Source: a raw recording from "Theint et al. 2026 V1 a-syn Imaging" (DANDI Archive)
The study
Lewy body dementias involve alpha-synuclein aggregates in cortical neurons and impaired visual perception. The authors inject primary visual cortex (V1) of Thy1-jRGECO1a mice with alpha-synuclein pre-formed fibrils, which seed aggregates, or a control solution, and image the awake mice through a cranial window over the following months.

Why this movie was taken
It is one of many recordings of spontaneous or visually evoked activity; nobody chose it for what it shows, so it may be uneventful. The mouse is awake and head-fixed before a black screen, 4 months after injection; the file does not say which injection. The field is in upper layers of V1, exact depth not given. Left: fluorescence of jRGECO1a, a red calcium indicator that brightens in neurons and their processes when they fire; it does not report aggregates. Right: same field, rise above each pixel's 30th percentile (dF/F), black 0% to white +60%; faint flickering grain is photon noise. Excerpt of 59.6 s, 150 frames, 0.4 s apart, each averaging four raw frames (10 Hz), so fast events are blurred. Frames were rigidly aligned; motion in depth remains, and bleaching is uncorrected. Pixels 1.1 µm.

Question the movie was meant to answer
What spontaneous activity occurs in this V1 field, where and when, and does it differ between fibril-injected and control mice?

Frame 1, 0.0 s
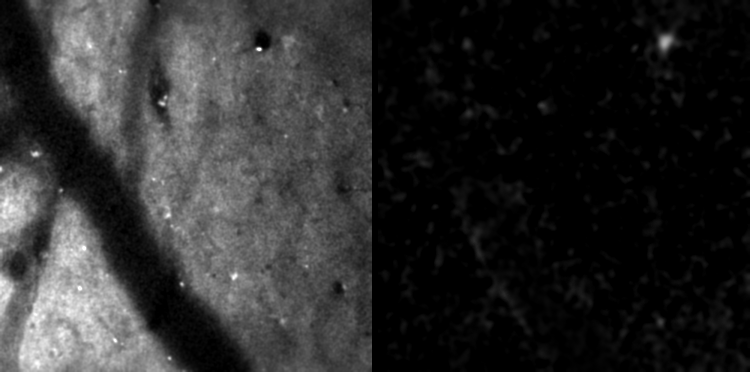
This is living visual cortex in an awake mouse: a mesh of dendrites and axons fed by blood vessels, which are dark because plasma and red cells carry no indicator. A wide surface-type vessel with side branches cuts through the tissue. The rest is mostly even, fine-textured neuropil with few distinct cell bodies, so the plane is probably in layer 1 or the top of layer 2, where the apical tufts of deeper pyramidal neurons receive long-range input. When a neuron fires, voltage-gated channels admit calcium, which binds jRGECO1a and brightens it; pumps then clear the calcium over hundreds of milliseconds. With only a black screen to see, activity should come mainly from internal circuits and arousal. The study asks whether seeded alpha-synuclein aggregates alter it, though this mouse's treatment is unknown.

At this moment the network is almost silent. One compact, roughly cell-sized spot beside a small dark round profile, probably a vessel cut across, is clearly above its baseline; it could be a soma or a knot of dendrite. Elsewhere the rise is near noise, and the faint streak along the large vessel's edge could be slight tissue movement. The small constant bright specks are probably indicator held in lysosomes or lipofuscin; they are not evidence of firing or of aggregates.

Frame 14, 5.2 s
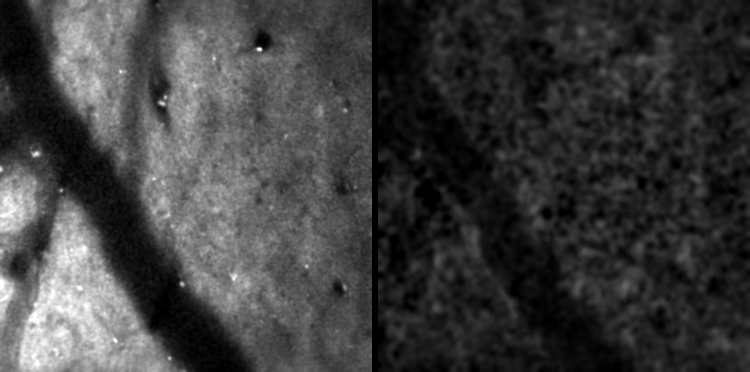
The few local signals die out, and by 5.2 s a faint rise is spread through the neuropil instead, with no cell or dendrite standing out. The spot beside the small vessel is gone by 0.8 s, returns weakly at 1.6 s and then fades, as expected if a soma or dendrite fired briefly and its calcium was pumped out. A second small spot beside the large vessel is up at 0.8 and 1.6 s and gone by 2.4 s, when nearly the whole field sits at baseline.

The diffuse rise could be weak, synchronous input to many fine processes, perhaps with arousal, but the brain is also moving. At 3.6 s vessel margins light up mainly on one side and a speck gains a crescent, which suggests sideways displacement more than dilation. By 5.2 s specks by the large vessel have dimmed, so they are not constant as noted earlier; a focus shift probably explains this and perhaps part of the broad rise.

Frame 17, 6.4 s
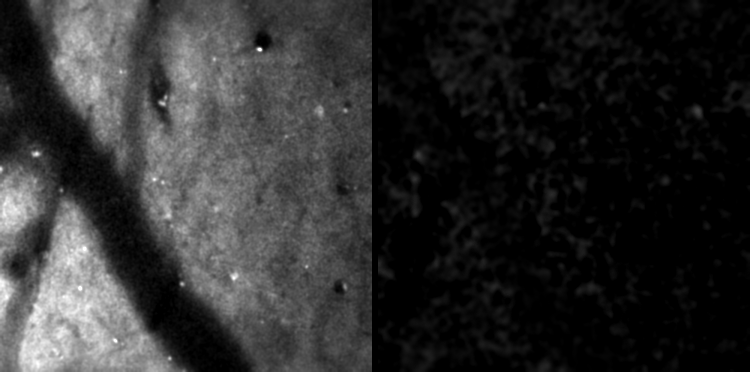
The shared neuropil signal ends here: it strengthens slightly to 5.6 s, weakens by 6.0 s and is almost gone by 6.4 s, with only faint remnants, mostly on the side nearer the large vessel. A fall within about 0.8 s fits calcium being pumped out of many fine dendrites and axons once a brief common input stops. It also fits tissue settling back into focus, because the dimmed specks beside the large vessel reappear as the signal fades. The faint rise inside that vessel's lumen, which has no indicator, likewise suggests some out-of-plane light. Neural and motion contributions therefore remain mixed.

One small spot in the tissue far from the large vessel behaves differently. It becomes distinct by 5.6 s and stays weakly above baseline at 6.0 and 6.4 s while its surroundings fall. It may be a small soma or a dendrite in cross-section holding calcium after firing, though a structure shifting into focus would look similar.

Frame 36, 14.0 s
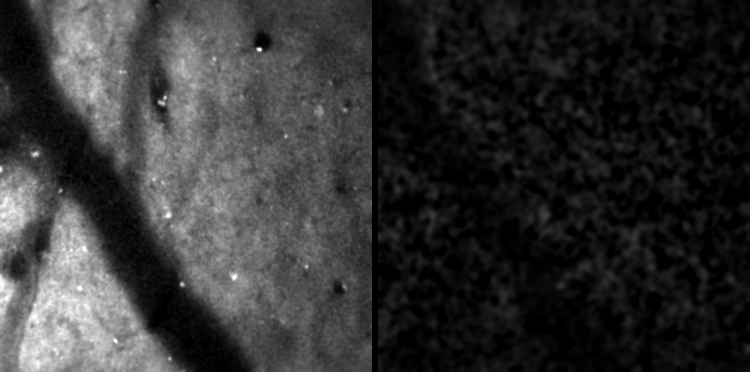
The network stays close to quiet for these seven seconds, with no soma or dendrite giving a convincing calcium transient. The neuropil's shared signal hovers near baseline. Its clearest swing is at 8.4 s, when the tissue far from the large vessel rises by about 7% for a single frame, but the side branch's margin and one side of the large vessel light up with it and the vessel lumen, which has no indicator, rises as much. Movement therefore explains that swing better than common input. Weaker rises at 7.6, 10.4 and 14.0 s are no larger than ordinary fluctuation. At 14.0 s specks beside the large vessel are still above their baseline, so nothing there singles out neural input either.

The brain is probably shifting repeatedly as the awake animal moves or breathes. At 8.4–8.8 and 12.8 s vessel margins brighten with a crescent at the small vessel's specks, a displacement pattern. The compact spots at 11.6 s mostly coincide with specks already in the tissue, so refocusing explains them better than firing.

The distant spot I thought might be holding calcium fades after 7.6 s and returns around 12.0 s soon after those specks, which weakens that firing interpretation.

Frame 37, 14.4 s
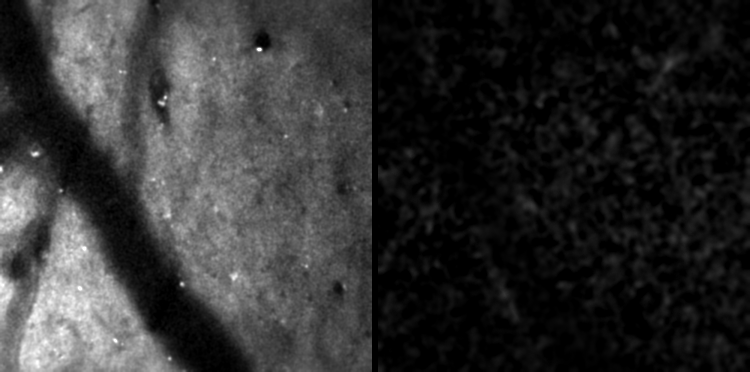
One slender process may be becoming active here, but the evidence is weak. In the tissue far from the large vessel, a faint, tapering oblique streak appears at 14.4 s that was absent at 14.0 s. Its shape suits a stretch of dendrite running partly within the plane, and calcium entry during local synaptic input or a back-propagating spike could brighten it within one frame. It follows no visible vessel edge or speck, so sideways displacement is an unlikely cause.

A depth shift is the stronger rival. Several specks beside the large vessel and within the tissue are dimmer than at 14.0 s, and that vessel's margins show faint edge signals, so an inactive process could have moved into focus. A decay while the specks stay dim would favour calcium. The diffuse neuropil signal remains weak and patchy, fading somewhat near the large vessel, with no soma standing out.

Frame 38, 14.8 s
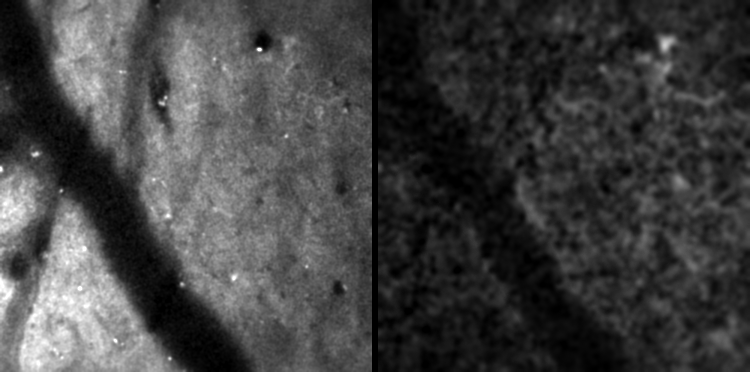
Many fine processes now brighten together, the clearest sign of network activity so far. Between 14.4 and 14.8 s the neuropil signal jumps by about 9% on average and by about 15% in the tissue far from the large vessel, against 6% in the wedge opposite. The vessel's lumen, which has no indicator, rises by about the same fraction as the tissue average, although it looks dark because dim regions are damped, so out-of-plane light remains part of the diffuse rise.

Within the rise, thin, winding processes emerge, and a small branched patch near the round vessel brightens most, about 35% above its surroundings. It lies within 2 µm of the spot that was active at 0.0 s. The streak seen at 14.4 s brightens further just beside it, so that streak was more likely the start of calcium entry into a dendrite. These could be apical tuft branches: in layer 5 neurons of V1, branches of one tuft usually take up calcium together (PMC6974354). Back-propagating spikes or shared input could drive this, perhaps during arousal; no soma is identifiable.

Movement is not excluded: a bright strip along one stretch of the large vessel's margin suggests some displacement, and inactive processes could have shifted into focus. The coming decay will help to judge this.

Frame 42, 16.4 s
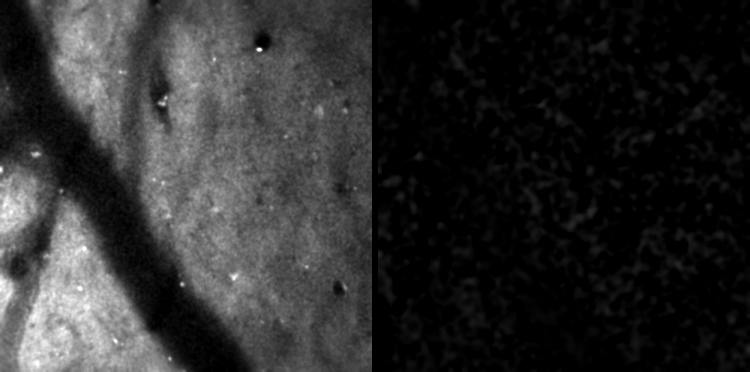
The network returns to quiet, and the way it does so suits a brief calcium event in the dendrites near the round vessel. The branched patch falls from about 35% above its surroundings at 14.8 s to 21% at 15.2 s and 5% at 15.6 s, and the thin, winding processes can no longer be traced at 15.2 s. That speed is not a sign of refocusing: in V1 neurons of Thy1-jRGECO1a mice the signal halves in about 0.11–0.18 s after a response (PMC6181368), so a brief dendritic event should be largely over within one frame. The patch's extra frame suggests a few spikes or a longer calcium rise there.

The broader neuropil signal is less clear. It roughly halves by 15.2 s, stays about 4–5% above baseline to 16.0 s and vanishes by 16.4 s, with the indicator-free lumen following it. A faint spot in the tissue far from the large vessel, dimmed at 14.8 s, also recovers at 15.2 s and strengthens to 16.4 s. A depth shift therefore probably contributed to the diffuse rise, and weak input to many fine processes remains only plausible.

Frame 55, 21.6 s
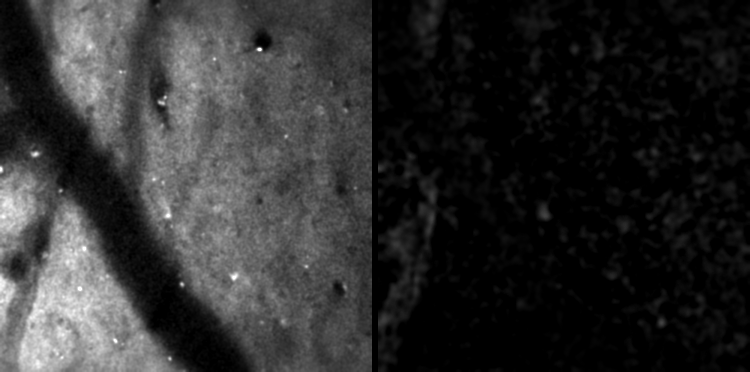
V1 shows two weak neuropil rises here and no firing by any identifiable cell. The larger comes at 18.4 s, when tissue far from the large vessel rises by about 8% and tissue beside it by 6%, against 3% in the wedge opposite; half of it is gone at 18.8 s and all by 19.2 s. The lumen rises by only 4%, and the distant faint spot stays visible, so weak shared input to fine processes is plausible. The second, at 20.8 s, is about 3% on the broad side only and has faded by 21.2 s, which is within ordinary fluctuation. The distant spot dims with it, as it did at 14.8 s, so a depth shift probably contributes there.

The compact spots at 19.2 and 21.6 s largely match specks in the tissue, so they are better explained by refocusing than by calcium entry into somata.

A slower change runs along the side branch joining the large vessel: its signal appears faintly by 20.0 s and is clear at 20.8 and 21.6 s. That vessel could be narrowing slightly, but displacement is more likely, because a margin of the large vessel also brightens and no change in the branch's diameter outlasts a single frame. No neuronal firing needs to be invoked there.

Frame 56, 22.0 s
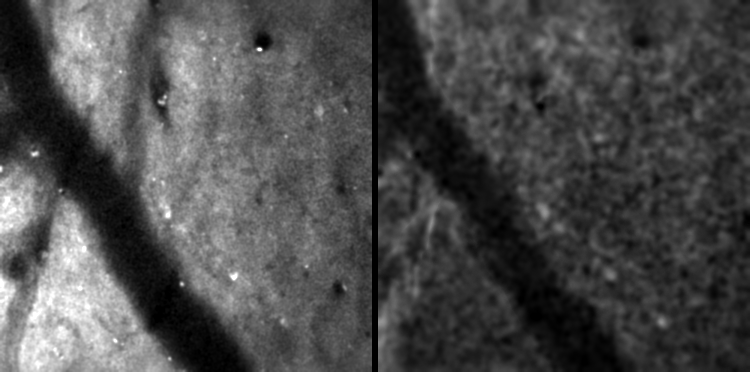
Most of the field's fine processes brighten together within 0.4 s, the broadest and strongest neuropil rise so far. Near-silent tissue at 21.6 s is about 14% above baseline at 22.0 s: roughly 14% in the tissue far from the large vessel, 10% in the wedge that barely took part at 20.8 s, and 19% in the tissue between the large vessel and its smaller neighbour. That unevenness does not suit a simple change in illumination. Calcium entering many indicator-filled dendrites and axons at once would fit, perhaps through shared input during an arousal shift, though arousal was not measured.

The vessels warn against taking the whole rise as calcium. The large vessel's lumen and the round vessel look dark only because dim regions are damped; in proportion they rise by about 13% and 10%, nearly as much as the tissue. Widespread activity above and below the plane could add such glow, but so could movement. The tissue does shift at this moment: the distant faint spot, lost in the second before, comes back brightly, and a thin line lights up along the side branch.

No soma stands out, and the brighter spots near the large vessel mostly overlie existing specks. A short streak in the tissue could be a dendrite.

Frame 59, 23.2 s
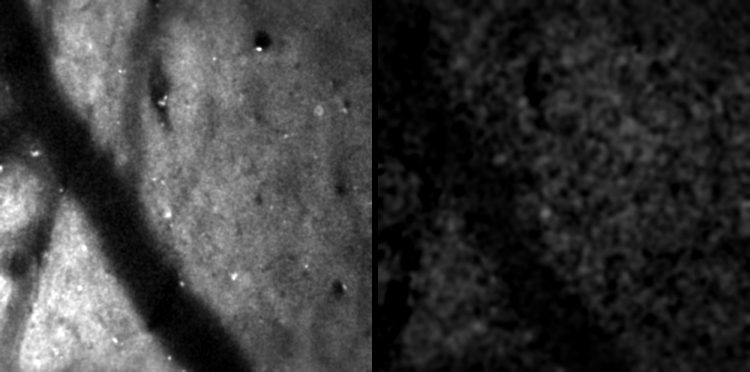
The fine processes lose their shared signal slowly, which makes the event at 22.0 s harder to read as one brief burst. The neuropil is about 14% above baseline at 22.0 s, 11% at 22.4 s, 9% at 22.8 s and still 6% at 23.2 s, so it takes about a second to halve. In V1 neurons of these mice the indicator's signal halves within about 0.2 s of a response (PMC6181368), so calcium clearance alone would have been faster. Either input to many dendrites and axons carries on for a second or more, as a change in arousal might cause, or the tissue is drifting back. The lumen, which has no indicator, falls in parallel.

Movement overlaps the fall. The large vessel's margin carries a thin bright line at 22.4 s that is lost by 22.8 s, the whole field shifts by about half a micrometre between those frames, and the streak near the side branch disappears. The distant faint spot stays bright throughout and sharpens into a small ring by 23.2 s. The ring might be a small cell with a dim nucleus, but its brightness tracks the tissue's shifts, so it is not evidence of firing. No soma shows a convincing transient.

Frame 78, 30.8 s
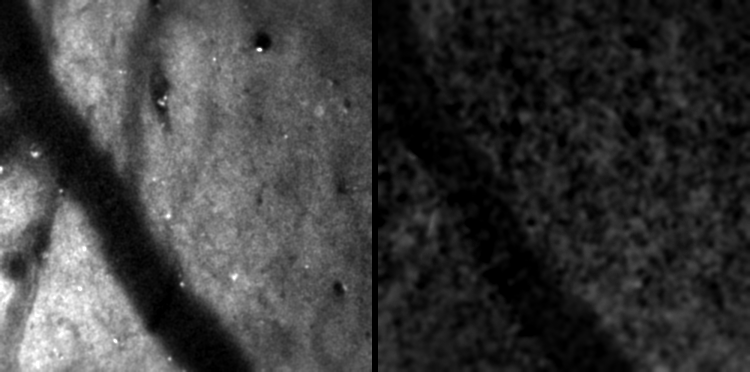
A second shared neuropil rise comes at 24.8–25.2 s, before the one at 22.0 s has fully died away. In the tissue far from the large vessel it reaches about 14%, as high as at 22.0 s, and beside that vessel about 13%, but between the large vessel and its smaller neighbour only 8% against 19% before. It therefore favours a different part of the field. Short bright processes show within it near the far end of the large vessel, and a compact spot at the field's border there rises at 24.8–25.6 s, so calcium entry into a group of dendrites or axons is a good candidate. Movement takes part too: part of the large vessel's margin brightens, specks beside it dim, and the indicator-free lumen rises by 7%.

The signal then ebbs to about 3% by 27.2 s. From 28.0 to 29.2 s the tissue on the broad side sits 5–9% above baseline while the lumen stays flat, so out-of-plane light explains this swing less well and modest ongoing input to fine processes is plausible. By 29.6–30.0 s it is largely gone, and at 30.8 s a rise of about 7%, shared by both sides of the vessel, comes with a similar change in the lumen and is not good evidence of renewed firing. No soma shows a convincing transient.

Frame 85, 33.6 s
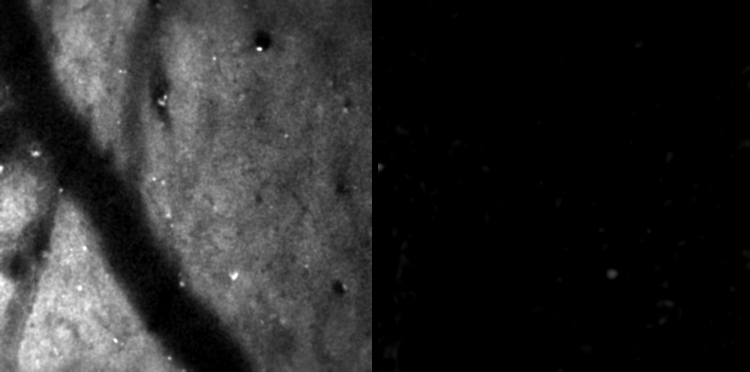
One cell-sized structure on the broad side of the large vessel fires here, the most convincing local transient so far. Nothing shows there at 32.0 s; at 32.4 s it stands about 70% above its surroundings, then falls to 39% at 32.8 s, 19% at 33.2 s and about 11% at 33.6 s. It is roughly 11 µm across, far too large for a bouton, so it is probably a small soma or a thick dendrite cut across. It matches no persistent speck; the nearest lies to one side and hardly changes. An abrupt rise and a fall by about half in each 0.4 s is the course expected of a short burst of spikes followed by calcium clearance, and it is unlike the reversible dimming of specks when the focus moves.

The neuropil rise around it is weak, up to about 9% in the far tissue at 32.4 s and smaller in the wedge. The lumen does not rise with it, which leaves room for some shared input, although a bright line along the large vessel's margin at 32.0 s shows displacement too.

By 33.6 s the shared signal has fallen about 5% below baseline almost everywhere, the lumen included, and the distant ring-like spot is lost, so the brain is probably moving. The one small spot remaining overlies a persistent speck, so refocusing explains it better than firing.

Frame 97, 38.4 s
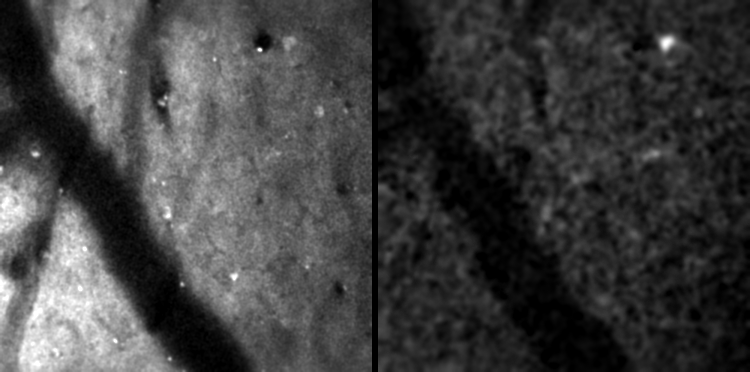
Calcium probably enters a local structure and much of the surrounding neuropil together here, after about four mostly quiet seconds. A patch beside the round vessel is silent at 37.2 s, stands 50% above its surroundings at 37.6 s, sags to about 33% at 38.0 s and is back at 48% at 38.4 s, while the constant speck on that vessel hardly changes. It is lobed and about 12 µm across, so it could be a soma or a knot of dendrite. It lies within 2 µm of the patch active at 0.0 and 14.8 s, so the same structure fires repeatedly. The dip and recovery suggest two bouts of spikes, because calcium from one would be pumped out by then.

The neuropil rises by 37.6 s and more evenly by 38.4 s, to about 10%, on both sides of the large vessel, whose lumen rises only about 4%. The distant ring-like spot remains visible, which makes shared synaptic input more likely than refocusing. A short streak at 38.4 s may be a dendrite. The faint rise at 35.2 s came with bright vessel margins and was gone by 36.0 s, so displacement probably contributed there.

A smaller structure, cut off by the far border of the field, also stands about 30% above its surroundings at 35.6–36.0 s and fades over the next second; it may be another brief calcium transient.

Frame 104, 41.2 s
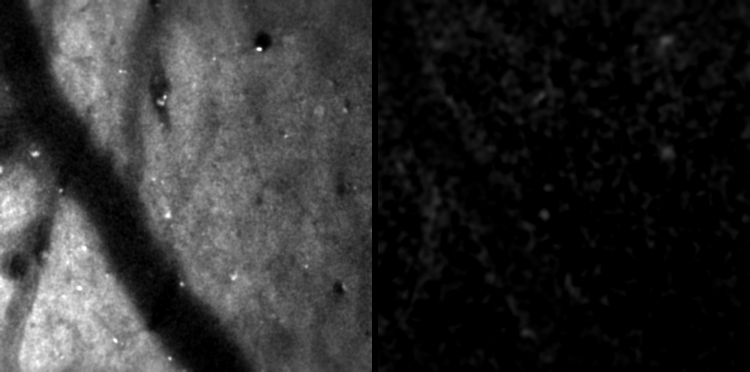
At least three local structures take up calcium one after another while the neuropil stays raised, the strongest evidence of neuronal activity so far. The patch beside the round vessel peaks at 38.8 s, about 75% above its surroundings, and is down to about 20% by 39.6 s. As it falls, a second compact structure on the broad side climbs from 38.8 s to a plateau near 58% at 40.0–40.4 s and drops to 22% by 40.8 s. It is the same structure, to within 1 µm, that fired at 32.4 s, but it now fires for about two seconds instead of briefly. A third, fainter patch near the large vessel's margin is clearest at 38.8–40.0 s. The streak at 38.4 s, which I called a possible dendrite, lies about 15 µm from the second structure and may belong to it.

One depth shift would hardly produce such staggered timing, nor the same two sites again, so these are probably small somata or dendritic knots firing in succession, perhaps under shared excitatory drive. Displacement persists: a line brightens along the side branch, the speck in the smaller vessel gains a paired bright and dark edge, and the lumen rises by up to 14%, so part of the diffuse rise of about 10% is not calcium in this plane. The neuropil weakens from 40.4 s and returns to baseline by 41.2 s, ending the episode.

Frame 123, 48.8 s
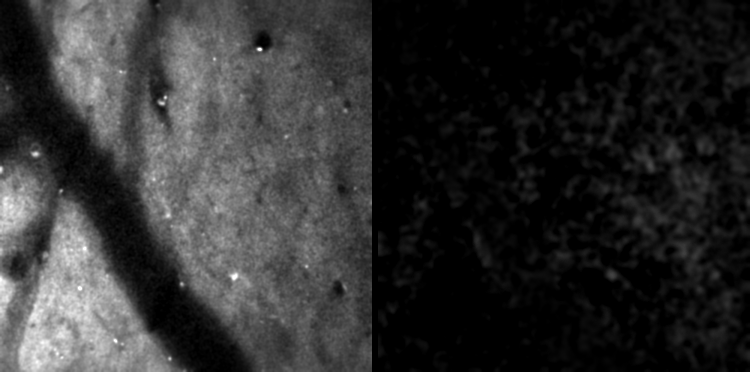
One more local structure fires here while the neuropil fluctuates only weakly. At the far border of the field, partly cut off, a compact structure climbs from 12% above its surroundings at 44.4 s to 37% at 44.8 s, 56% at 45.2 s and a peak near 75% at 45.6 s, then drops to 34% at 46.0 s and about 20% by 46.4 s. It also brightened at 35.6–36.0 s. Sideways displacement stays well below a micrometre at this time, so something bright sliding into view is unlikely; a soma or dendrite firing repeatedly over about a second fits better. At 45.2–45.6 s a fainter, elongated spot on the broad side rises by about 20% and may be a stretch of dendrite. The structures active at 37.6–40.8 s stay quiet.

The shared signal is weak. The rise at 42.4 s comes with bright outlines along the side branch and then the large vessel's margin, and follows a brief fall of the whole field below baseline at 42.0 s, so displacement probably contributes. At 46.4 and 47.6 s the distant ring-like spot stays visible, so low-level shared input to fine dendrites and axons is plausible.

By 48.8 s only the tissue farther from the large vessel remains raised. The ring has blurred and specks have changed, so this unevenness probably reflects a tilt or depth shift.

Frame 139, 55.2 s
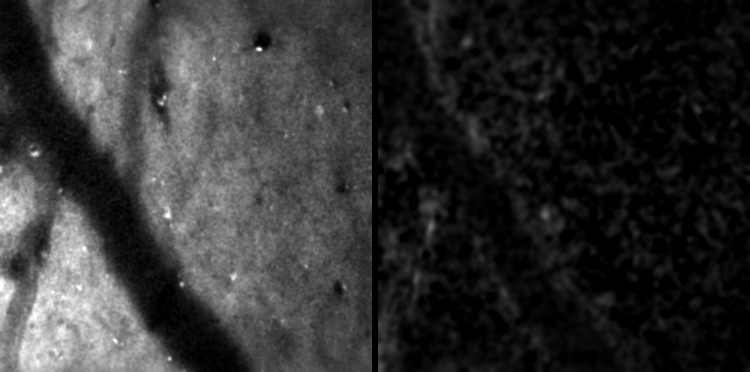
The structure beside the round vessel fires once more in an otherwise quiet stretch. It stands 18% above its surroundings at 49.2 s, 35% at 49.6 s and 18% at 50.0 s, and is down to 4% by 50.4 s, with the position and outline it had at 0.0, 14.8 and 38.8 s. A fainter spot about 50 µm away brightens with it at 49.6 s and could be one of its branches or a neighbour. A rise and fall within about a second fits a short burst of spikes; the neuropil as a whole stays at baseline, so this is local firing and not a shared event.

Most other changes are probably tissue shifting. The faint neuropil signal far from the large vessel at 48.8 s is gone by 50.0 s, when signal appears instead near that vessel, and the ring-like spot sharpens at the same time, which supports a tilt or depth shift over spreading activity. A compact structure beside a speck near the large vessel is raised at 50.0–50.8 s, missing at 52.0 s and weakly back at 53.2–54.0 s. Repeated calcium entry into a small dendrite is possible, but refocusing fits at least as well, because specks beside it change too.

The broad rise at 53.2 s is no larger than ordinary fluctuation. By 55.2 s outlined vessel margins and a brightened speck again point to displacement.

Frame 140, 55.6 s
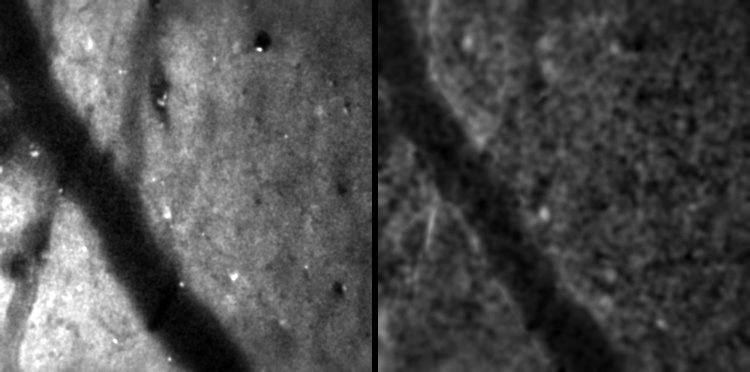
Many of V1's fine processes may take up calcium together here, ending the quiet spell. Within 0.4 s the neuropil rises from near baseline to about 14%, in size and abruptness like the rise at 22.0 s. It is 12–13% in the wedge, beside the large vessel and in the far tissue, and about 17% in the tissue between the large vessel and its smaller neighbour. A brief shared input to dendrites and axons would fit.

The vessels argue for caution. The large vessel's lumen, which has no indicator, looks dark only because dim regions are damped; in proportion it rises by about 19%, more than the tissue. Light from outside the plane or a movement of the brain must therefore make up part of the change, and calcium in the plane cannot be separated from it. The brain does move at this moment: the ring-like spot dims, a speck in the broad tissue brightens, and a sharp line appears along the side branch.

The brightest compact spot, near the large vessel, overlies a speck and was already raised at 55.2 s, so it is not new firing. A small spot near the round vessel is too weak to call, and the patch that fired beside that vessel at 49.6 s takes no part.

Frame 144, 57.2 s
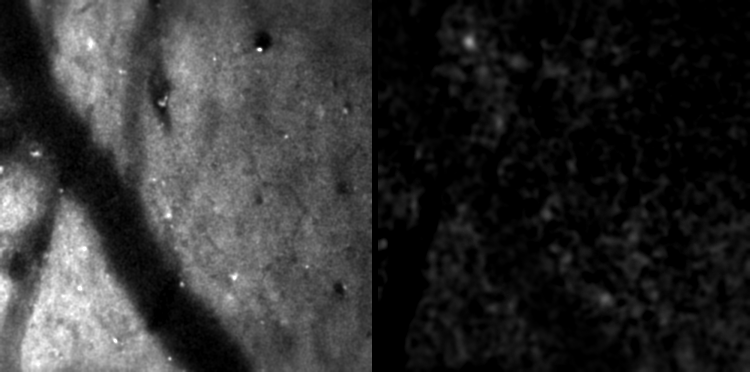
V1's shared signal peaks at 56.0 s, about 18% above baseline and the largest of the recording so far, stays near 15% at 56.4 s, falls to 7% by 56.8 s and is almost gone by 57.2 s. Common input to dendrites and axons lasting about a second could drive it, but movement is at least as good an explanation. The large vessel's lumen, which has no indicator, rises by about 29% at 56.0 s, more than any tissue measured, and falls in step. The wedge-side margin of that vessel brightens at 56.0 and 56.4 s, the distant ring-like spot dims sharply, and the tissue's fine pattern departs further from its usual one than at any earlier time. The calcium part of this rise is therefore unknown.

The compact spot near the large vessel peaks with the neuropil but overlies a speck. A fainter patch on the same margin, where a third structure seemed active at 38.8–40.0 s, rises to about 27% above its surroundings at 56.0 s; calcium entry is possible there. The structures that fired most clearly earlier, beside the round vessel and deeper in the broad tissue, stay silent.

The side branch and smaller vessel darken from 56.4 s. Dilation after activity is possible, but no lasting change in either vessel's diameter can be measured, so displacement is likelier.

